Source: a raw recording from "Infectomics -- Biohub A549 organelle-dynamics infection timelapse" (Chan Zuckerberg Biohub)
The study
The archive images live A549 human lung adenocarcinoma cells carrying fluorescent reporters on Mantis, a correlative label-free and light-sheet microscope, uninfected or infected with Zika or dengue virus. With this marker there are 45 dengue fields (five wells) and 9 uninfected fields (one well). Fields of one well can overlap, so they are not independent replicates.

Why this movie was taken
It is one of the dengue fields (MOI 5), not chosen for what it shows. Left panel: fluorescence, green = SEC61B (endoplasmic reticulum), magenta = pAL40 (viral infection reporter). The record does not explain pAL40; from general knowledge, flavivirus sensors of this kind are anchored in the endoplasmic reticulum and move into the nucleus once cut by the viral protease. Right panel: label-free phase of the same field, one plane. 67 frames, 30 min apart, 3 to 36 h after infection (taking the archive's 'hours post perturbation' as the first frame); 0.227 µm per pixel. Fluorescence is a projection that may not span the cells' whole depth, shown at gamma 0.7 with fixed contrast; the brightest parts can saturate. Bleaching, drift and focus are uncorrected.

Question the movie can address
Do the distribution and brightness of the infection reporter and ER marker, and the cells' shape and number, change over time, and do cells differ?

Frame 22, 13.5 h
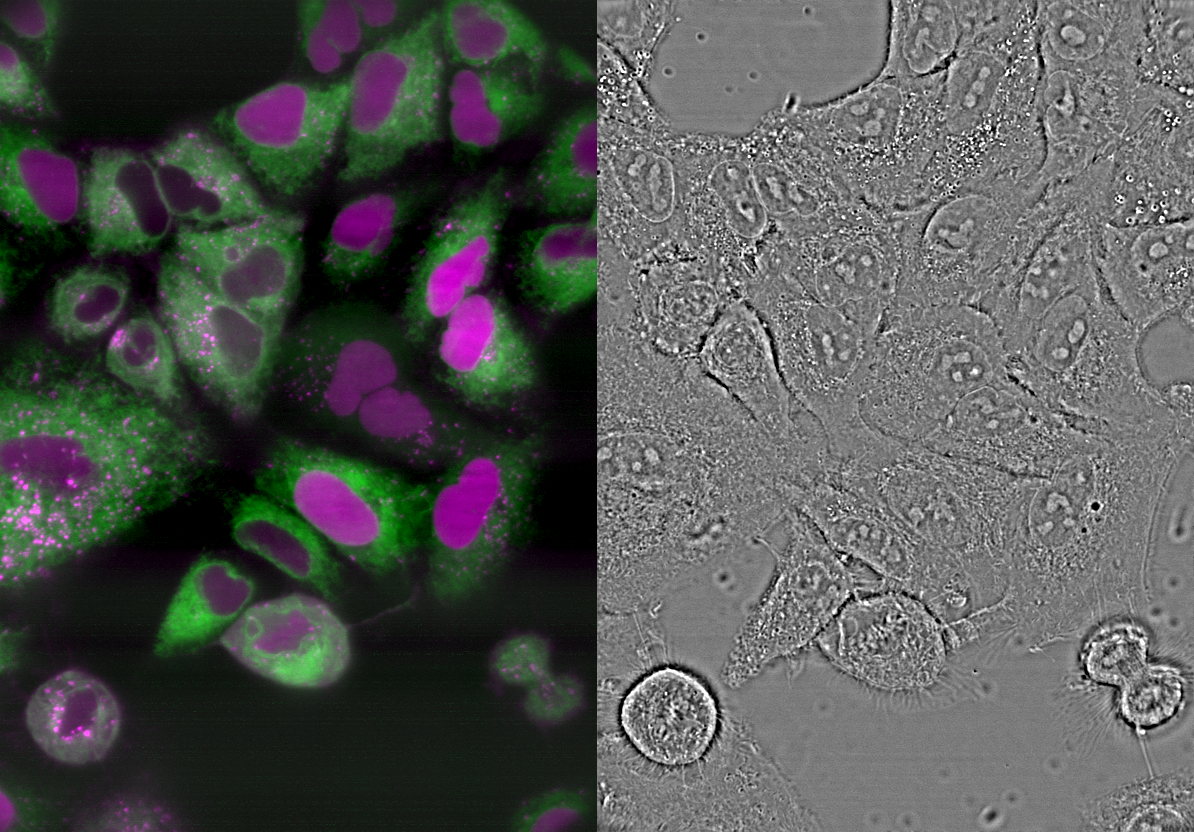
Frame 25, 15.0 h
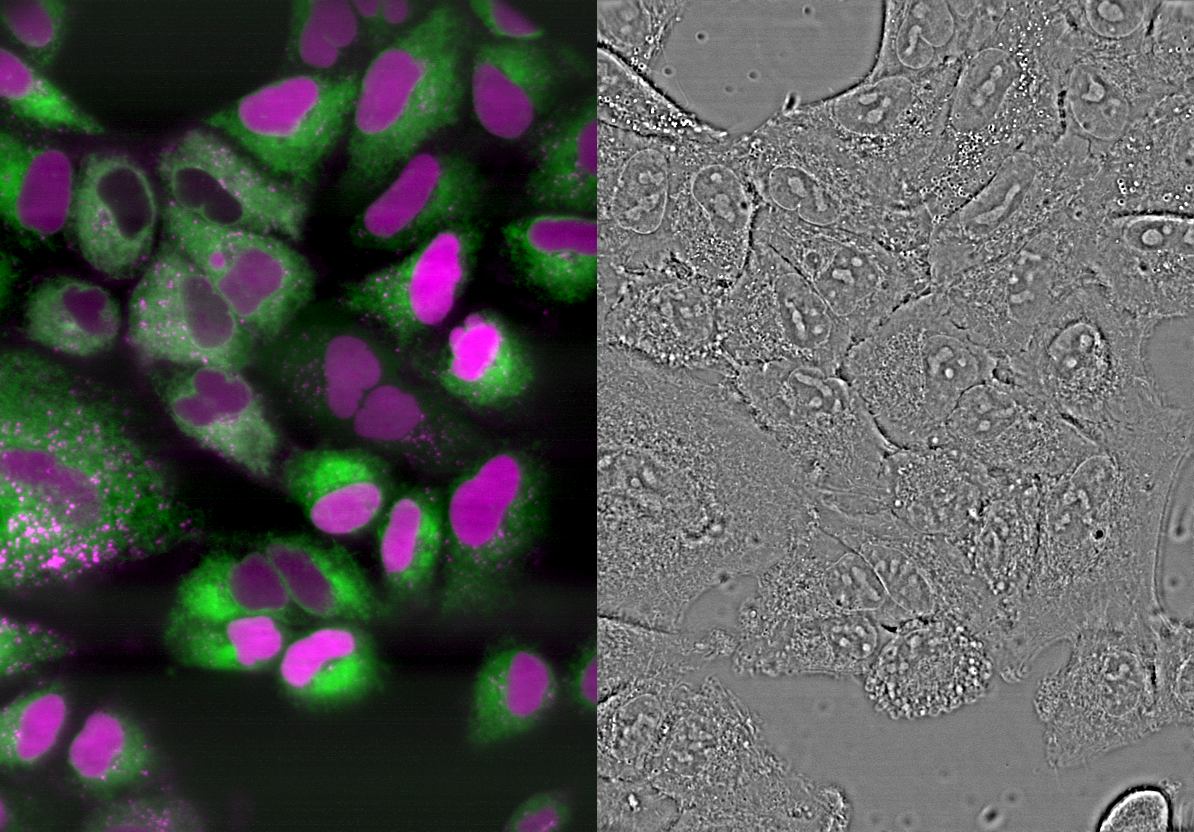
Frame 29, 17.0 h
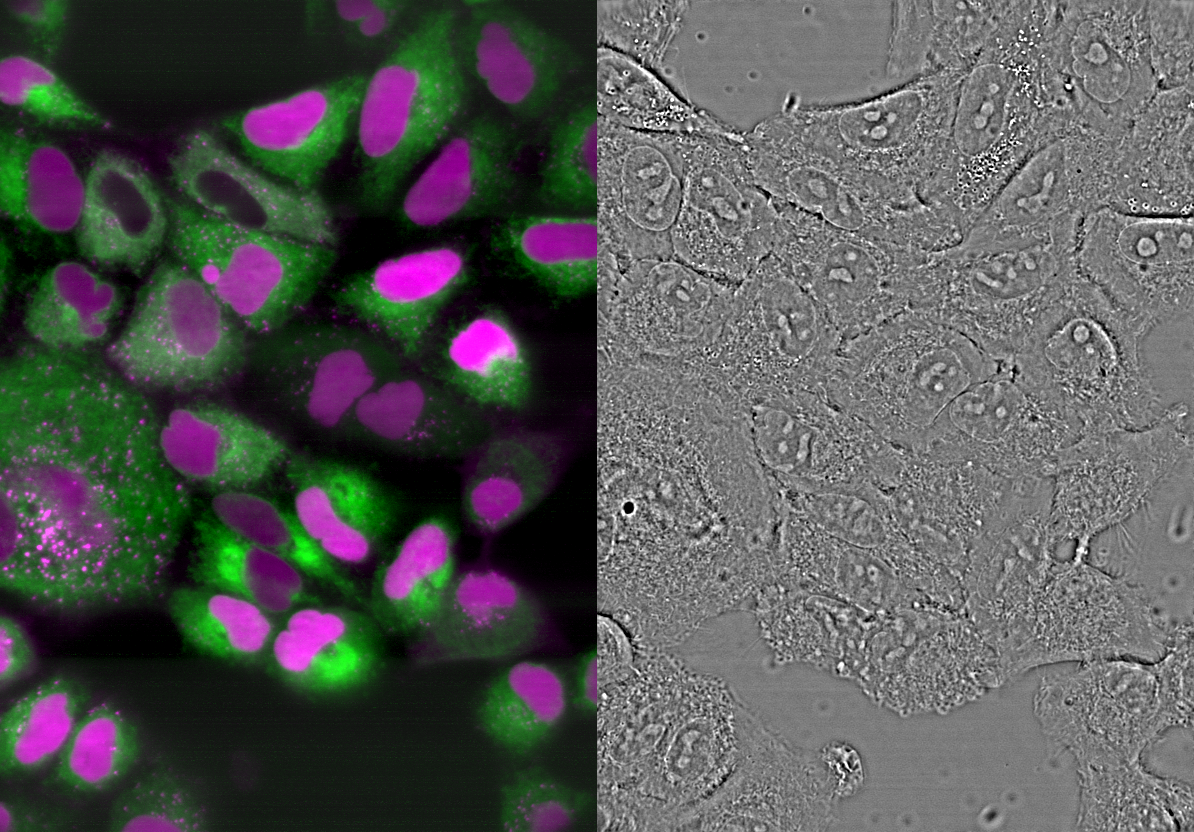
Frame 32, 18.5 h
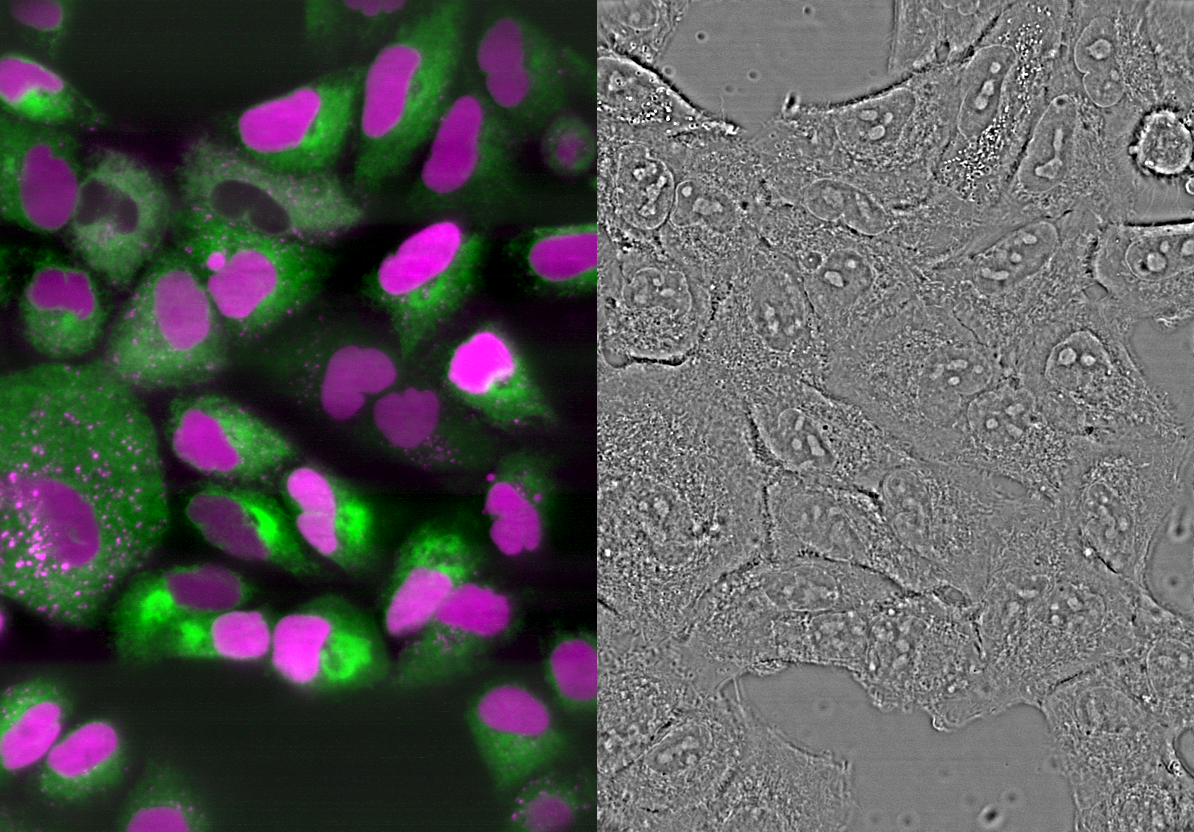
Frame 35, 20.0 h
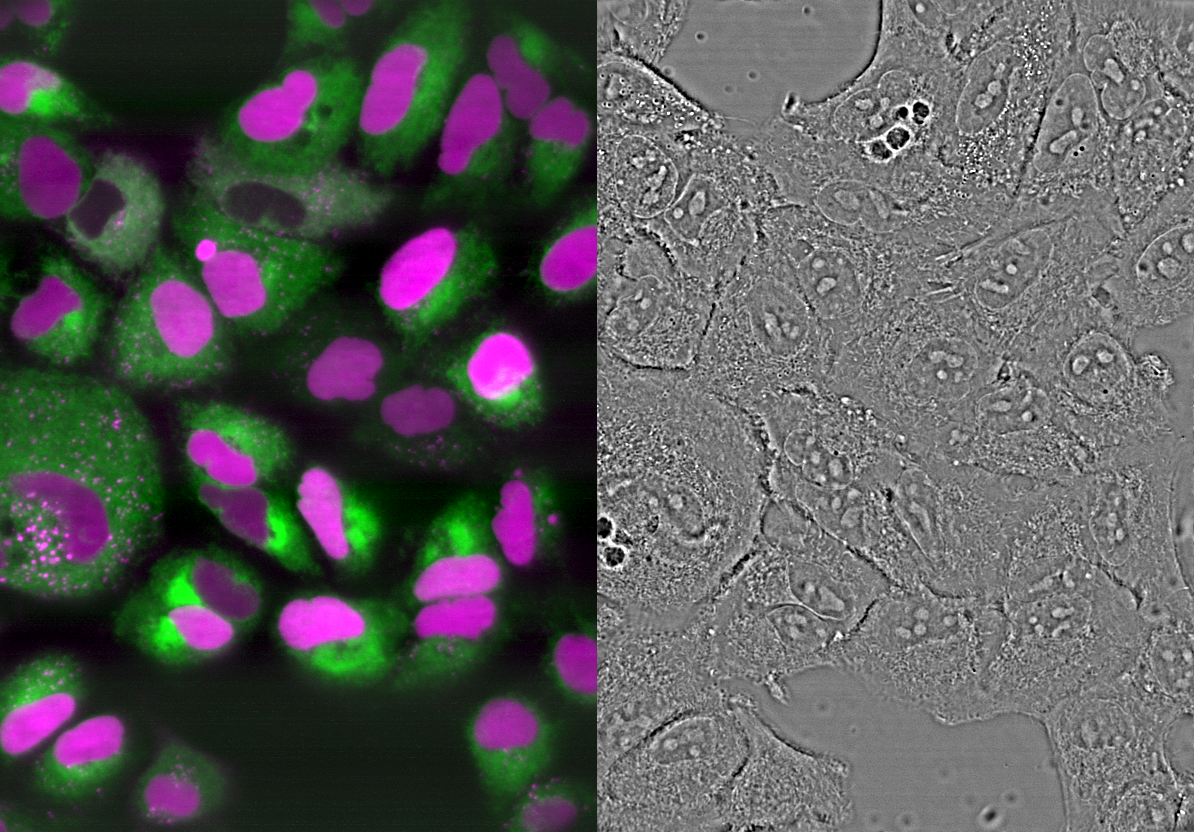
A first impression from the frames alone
A long-lived, import-competent micronucleus appears to concentrate pAL40 more than its own main nucleus. Frames: a small rimmed body is empty at about 12-14 h, fills from 14.5-15 h in step with its nucleus, and around 20-22.5 h looks brighter than that nucleus; it is still discernible at 36 h. Established: micronuclei often import poorly and rupture, and a thin body should look dimmer in a projection. Inference: this envelope is intact and imports well, perhaps with little export or little chromatin to exclude reporter. If typical, a released nuclear reporter gives a live readout of micronuclear integrity. Saturation and overlap limit the brightness comparison.

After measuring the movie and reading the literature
Two micronuclei look brighter than their nuclei
In two dengue-infected cells, a small extra nucleus left over from a cell division filled with the infection reporter and looked brighter than the main nucleus beside it, and one of the two later vanished within half an hour as its main nucleus brightened; the flattened images cannot prove a higher concentration.

Two tests this claim needs could not be run: depth-resolved intensity, because only a projection is available, and DNA staining. What follows is therefore about projected brightness in two cells.

In the main movie a cell divides at 9.5-10.5 h. An hour later a small round space free of the ER marker lies beside the upper daughter's nucleus. It gains an ER rim and stays with that nucleus until 36 h. Its birth, rim and uptake of a nuclear reporter make it a micronucleus with high probability.

Reporter enters both compartments from about 14.5 h. In 7 of 7 unclipped frames measured from 14.5 to 18 h the micronucleus is 1.3 to 1.7 times as bright as its nucleus. From 19 to 24 h it is clipped and ratios are minimum values. At 25-26 h the two are equal within 7%, and later ratios are 1.03-1.18, mostly clipped. The first reader was right that it is brighter, but the excess starts earlier than stated and is not steady. Cytoplasmic light is too weak to explain it after 16 h, though it inflates the earliest ratios.

One of four other dengue movies, in well A4, holds a second case. Only one frame there is both clean and unclipped (1.69 at 15.5 h), but the clipped ratio is still at least 1.75 at 28.5 h. That persistence argues against a purely kinetic cause, which the main movie alone had suggested.

The A4 body disappears between 28.5 and 29 h and its ER void closes. The main nucleus brightens by 28% in that step, the largest among 28 tracks, but by only 17% over its level a few frames earlier; some neighbours rise too, and two segmentations disagree on the integrated gain. Envelope collapse with recapture by the nucleus is the leading inference, from one event; fusion remains open.

Could the projection have produced the excess? Possibly, at about 30%: its type is undocumented and a round body beside a flat nucleus could look brighter. Against this are the ER signal above the body and the lack of additive seams, neither decisive.

The best explanation is an import-competent micronucleus in each cell. Why it looks brighter (envelope per volume, chromatin content or export) is untested. Reporter-empty voids and one dimmer body elsewhere may be counterexamples, so nothing is said about what is typical.

The record has no paper. Nearest known is PMC8605325: intact micronuclei hold NLS reporters and ruptured ones lose them. Dengue-cleaved NLS reporters are also published (PMC9640912). What remains is brightness above the own nucleus in two cells, not found in the passages read.

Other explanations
1) Projection/depth artefact as the source of the excess (about 30%): the projection type is not stated, and a round 4-5 um body beside a flattened nucleus could look brighter if planes are summed or averaged, or if the kept planes favour it; the non-monotonic B2 ratios fit this. Against: 1.5 would need a nucleus about 3 um thick; more ER signal lies over the body than over the nucleus (green 1.2-1.9 times in B2, up to 3 in A4); no additive seams where bodies abut, although this may only mean no true overlap. 2) Cytoplasmic overlap alone (about 3%): too weak after 16 h, but it does inflate 13.5-15 h. 3) Reporter inclusion, lysosome or ER whorl (about 4%): puncta are smaller and fade; this body excludes SEC61B before filling and follows the nuclear time course. 4) Bleb or lobe joined to the nucleus (about 5%): a dip at 18 h (105, between 188 and 139) and different levels for hours, but no connection can be excluded out of plane; from about 20 h it abuts the nucleus. 5) Engulfed apoptotic body (about 2%): born right after mitosis, before nearby deaths. 6) Clipping: cannot create the excess; it hides its size. 7) A4 loss by moving out of the imaged slab or by extrusion: the ER void closes and the nucleus brightens together, but illumination change explains part of the brightening.

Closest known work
Nearest opened: PMC8605325 (passages): intact micronuclei hold 3xGFP-NLS, ruptured ones do not, and almost all micronuclei could import. Same: nuclear reporter as integrity marker. Differs: RPE-1, Mps1 inhibitor, no infection. Left as new: projected signal above the own nucleus in 2 cells during filling with a virus-released reporter; the passages read do not give this, but the full paper was not read. PMC8080619 (passages): review; import and pore defects of lagging chromosomes, irreversible rupture; these two bodies import at least as well as their nuclei. PMC6505630 (passages): PtK1 micronuclei without the rupture or transport defects of other cells. PMC9640912 (passages): ER-anchored NLS reporter cut by dengue protease, nuclear from about 8 h; no micronuclei in the passages found. PMC13761373 (abstract only): NLS-GFP of nuclear blebs and ruptures. PMC11445188 (abstract only): early micronuclear rupture imaging. From memory only and not found: work on RCC1 and transport defects in micronuclei, which must be read before any novelty claim.

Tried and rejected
Bright-blob and SEC61B-void detectors gave mostly nuclear edges, lobes and puncta; they recovered both known bodies but need sorting by eye, so no frequency is claimed. Reporter-empty round voids exist (B4 frame 44 at 281,263; B3 frame 26 at 323,451); they may be vacuoles or non-importing micronuclei, and if the latter they count against the pattern being typical. A dimmer body touching a nucleus in A4 (about 459,682) was not followed and could also count against it. The first A4 nucleus segmentation was unreliable and a watershed was used instead; the two disagree on the size of the integral gain. A purely kinetic excess was rejected as a general cause because A4 does not fade. Dengue-and-micronuclei searches found nothing relevant.

